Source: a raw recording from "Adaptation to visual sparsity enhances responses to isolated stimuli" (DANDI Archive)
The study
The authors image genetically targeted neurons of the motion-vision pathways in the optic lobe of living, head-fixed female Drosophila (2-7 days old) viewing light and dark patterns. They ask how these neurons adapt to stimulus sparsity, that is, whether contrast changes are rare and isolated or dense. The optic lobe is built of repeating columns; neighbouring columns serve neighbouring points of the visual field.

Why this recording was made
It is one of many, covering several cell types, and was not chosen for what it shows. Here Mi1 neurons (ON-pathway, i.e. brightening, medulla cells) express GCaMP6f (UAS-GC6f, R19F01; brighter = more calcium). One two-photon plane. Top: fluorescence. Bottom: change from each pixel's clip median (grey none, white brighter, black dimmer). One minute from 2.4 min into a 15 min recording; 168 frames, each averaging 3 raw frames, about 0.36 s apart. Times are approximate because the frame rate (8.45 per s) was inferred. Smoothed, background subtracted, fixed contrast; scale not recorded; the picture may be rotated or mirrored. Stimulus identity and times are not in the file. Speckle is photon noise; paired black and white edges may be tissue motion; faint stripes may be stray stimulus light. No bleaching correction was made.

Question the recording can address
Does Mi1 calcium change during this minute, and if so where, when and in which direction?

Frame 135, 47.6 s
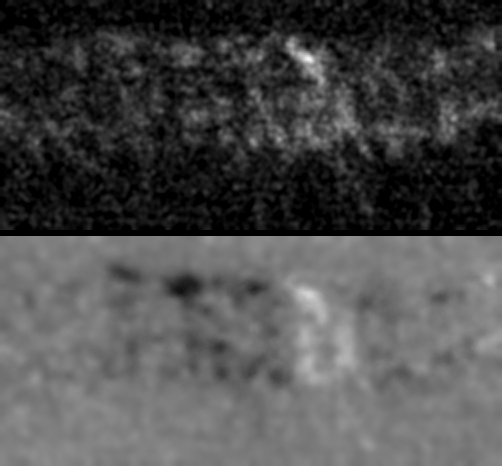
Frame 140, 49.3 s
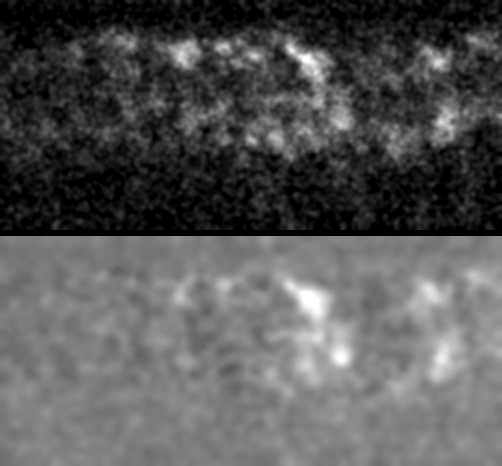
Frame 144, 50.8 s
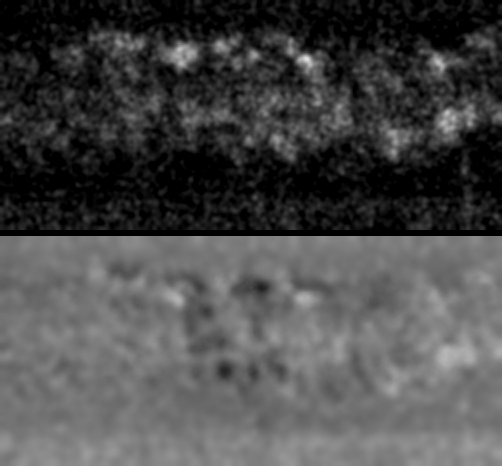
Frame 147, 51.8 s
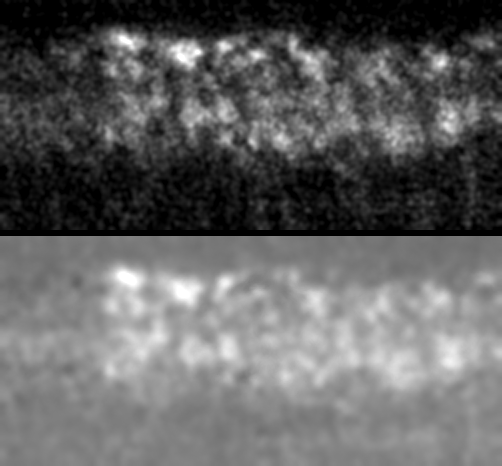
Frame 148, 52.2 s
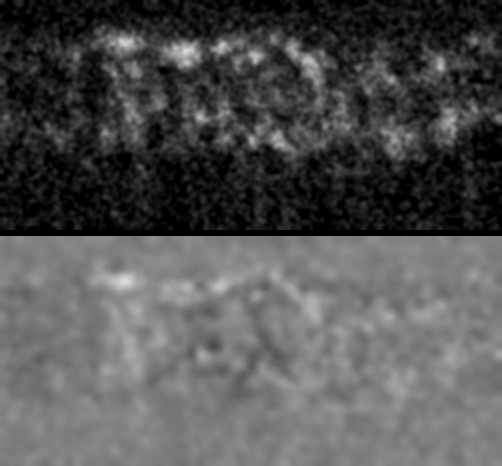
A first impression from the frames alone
Late Mi1 surges recur about every 2.5 s, as if set by a clock. Seen in frames, with 54.3 s taken from the notes: surges fall at 49.3, 51.8, 54.3, 56.8 and 59.3 s (frames 140, 147, 154, 161, 168), every seven movie frames. The edge column is also high at 46.9 s (frame 133), one step earlier. Central deficits fall between them (50.8, 54.0, 55.7-56.1 and 57.9 s). Several earlier rises also sit near a seven-frame grid with another phase (0.7, 3.2, 5.7, 8.2, 18.1, 25.6, 40.8, 43.3 and 45.8 s), although others do not (14.9, 21.3 and 39.0 s). Inference: a regular stimulus update, perhaps at this interval or a fraction of it, would put one clock under a pattern the notes read as irregular. Rhythmic brain movement or focus change is the main rival, because arbors sharpen at some of these steps. I picked the times from the notes, so selection could exaggerate the regularity.

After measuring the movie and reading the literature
Late fly-neuron surges: real, but no proven clock
Near the end of this one-minute movie, fly Mi1 visual neurons brighten together five times at gaps of roughly two to three seconds, but the gaps are uneven, the regularity depends on how events are picked, and no such rhythm is detected earlier, so ordinary responses to an unrecorded visual stimulus are the likeliest cause.

The claim of a clock needs one test that cannot be run: surge times against the stimulus log, which the file does not hold. What follows concerns one minute of one fly.

Mi1 neurons are columnar, so a bright band marks a part of visual space where the fly's ON pathway is active. For most of the minute, bands with sharp, fixed borders rise and fall largely separately. In the last 10 s they become more synchronous: mean correlation between bands is 0.82 in frames 144-168, against 0.37 and 0.53 earlier. Five surges raise 5 or 6 of 7 bands each. This is a change of degree, since two earlier events also raised 5 of 7. That much is seen.

The regular timing is weaker. True peaks are at frames 141, 147, 154 and 162, with 168 still high as the movie ends; two of the reader's five times were shoulders. Intervals are 6, 7, 8 and at least 6 frames, mean near 2.45 s. The first surge has a different map, and a smaller event at frame 150 is off the grid. Whether the run looks regular depends on choices: at high event thresholds p=0.017-0.072, but at thresholds that admit frame 150, or without the last frame, p=0.10-0.70; 2 of 10 variants fall below 0.05. The same test recognises true flash trains in the other movies, clearly in two and marginally in a third. Frames 1-128 show no excess at the claimed period (p=0.21), though an injected rhythm is detected; the late segment alone is too short for a spectrum. One clock under the whole minute is not supported.

In-plane movement explains no more variance than chance, and axons brighten much less than arbors during the surges. The dips at 159 and 164 are less secure, because axons dim there too. Focus was not measured independently, and averaging three raw frames could alias faster modulation into a slow interval.

No other movie repeats the rhythm (0 of 5), but all cover other minutes. Three show clocked responses at about 2.05 s, two of them Mi1.

The likeliest explanation, inferred, is a stimulus that became more uniform across the field, answered as expected of an ON cell. A short regular stimulus block is the main alternative and equally ordinary. The nearest opened paper (PMC6823504) images Mi1 under full-field flicker; only the unproven spacing would be new. The source paper's text was not found. Score low.

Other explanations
1. Regular stimulus events in the last 10 s only, near 2.45 s (about 20%). For: small fit residuals, 5-6 of 7 bands rising together, and real clocked flashes in 3 of 5 other movies (L5: mean 2.04 s, CV 0.03). Against: intervals of 6-8 frames (CV 0.12), the off-grid event at 150, a first surge of different shape, and loss of significance without the last frame. One clock under the whole minute is disfavoured: frames 1-128, p=0.21 with a sensitive control.

2. In-plane brain movement. Tested and not supported: seven motion terms explain 17% of late variance against 18% expected by chance, and all five surges survive (residuals +11 to +14). Displacement has its own rhythm near 1.22 s, half the claimed interval, but the surges are not locked to it (R=0.30 in both axes, p>0.9; only five events, so low power).

3. Focus or gain change. Not supported for the surges, since axons rise little; not excluded for the dips: at 164 axons fall as much as arbor (-0.30, -0.33), at 159 by -0.22 against -0.43. Sharpness correlates with brightness (late r=-0.72), but it is divided by the mean and inflated by noise in dim frames, so it cannot decide.

4. Stray stimulus light. Row stripes grow late (143-144, 158) but do not follow the surges (late r=-0.10).

5. Averaging and excerpting. Each movie frame averages 3 raw frames (8.45/s, itself inferred), so modulation faster than about 1.4 Hz is attenuated but could alias to an apparent 2.5 s interval; untestable without raw data. Background subtraction could deepen dips. The clip ends on surge 168, and the regularity test depends on that frame.

6. Intrinsic or eye-movement rhythm (under 3%). No evidence; eye position was not recorded.

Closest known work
Nearest opened: PMC6823504 (passages). Same: Mi1 arbors with the R19F01 driver, two-photon imaging at about 13 Hz, full-field stimuli. Different: voltage and glutamate indicators, stochastic 60 or 120 Hz flicker, no 2.5 s rhythm in the passages read. What would be left as new is only the approximate 2.45 s spacing of five surges, which is not established.

PMC8371135 (passages opened): medulla calcium imaging with 2 s full-field flashes, 4 s intervals, and 5-degree bars updated every 100 ms. Different: OFF-pathway cells and timings.

PMC10103069 (passages opened): spontaneous retinal movements activate visual neurons; a lead for the eye-movement rival. Different: recordings from lobula plate cells; no regular 2.5 s rhythm in the passages read.

The dataset's own Mi1 flash trains at about 2.05 s are closer than any paper.

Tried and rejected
Periodograms of seven traces in five segments against AR(1) surrogates: no peak survives the search over periods. Peak-timing test with period free. Multitaper multi-column spectrum with injected controls. Regular-run search: first one threshold, p=0.04, then ten threshold and end-frame variants, p=0.017-0.70, with flash-train controls. Between-band synchrony. Displacement (validated on a known shift), sharpness, dark-row stripes (first attempt, a check, failed on a software argument). Axon versus arbor gain. Phase-locking to displacement and motion regression. Duplicated frames none, saturation 0.02% of pixels.

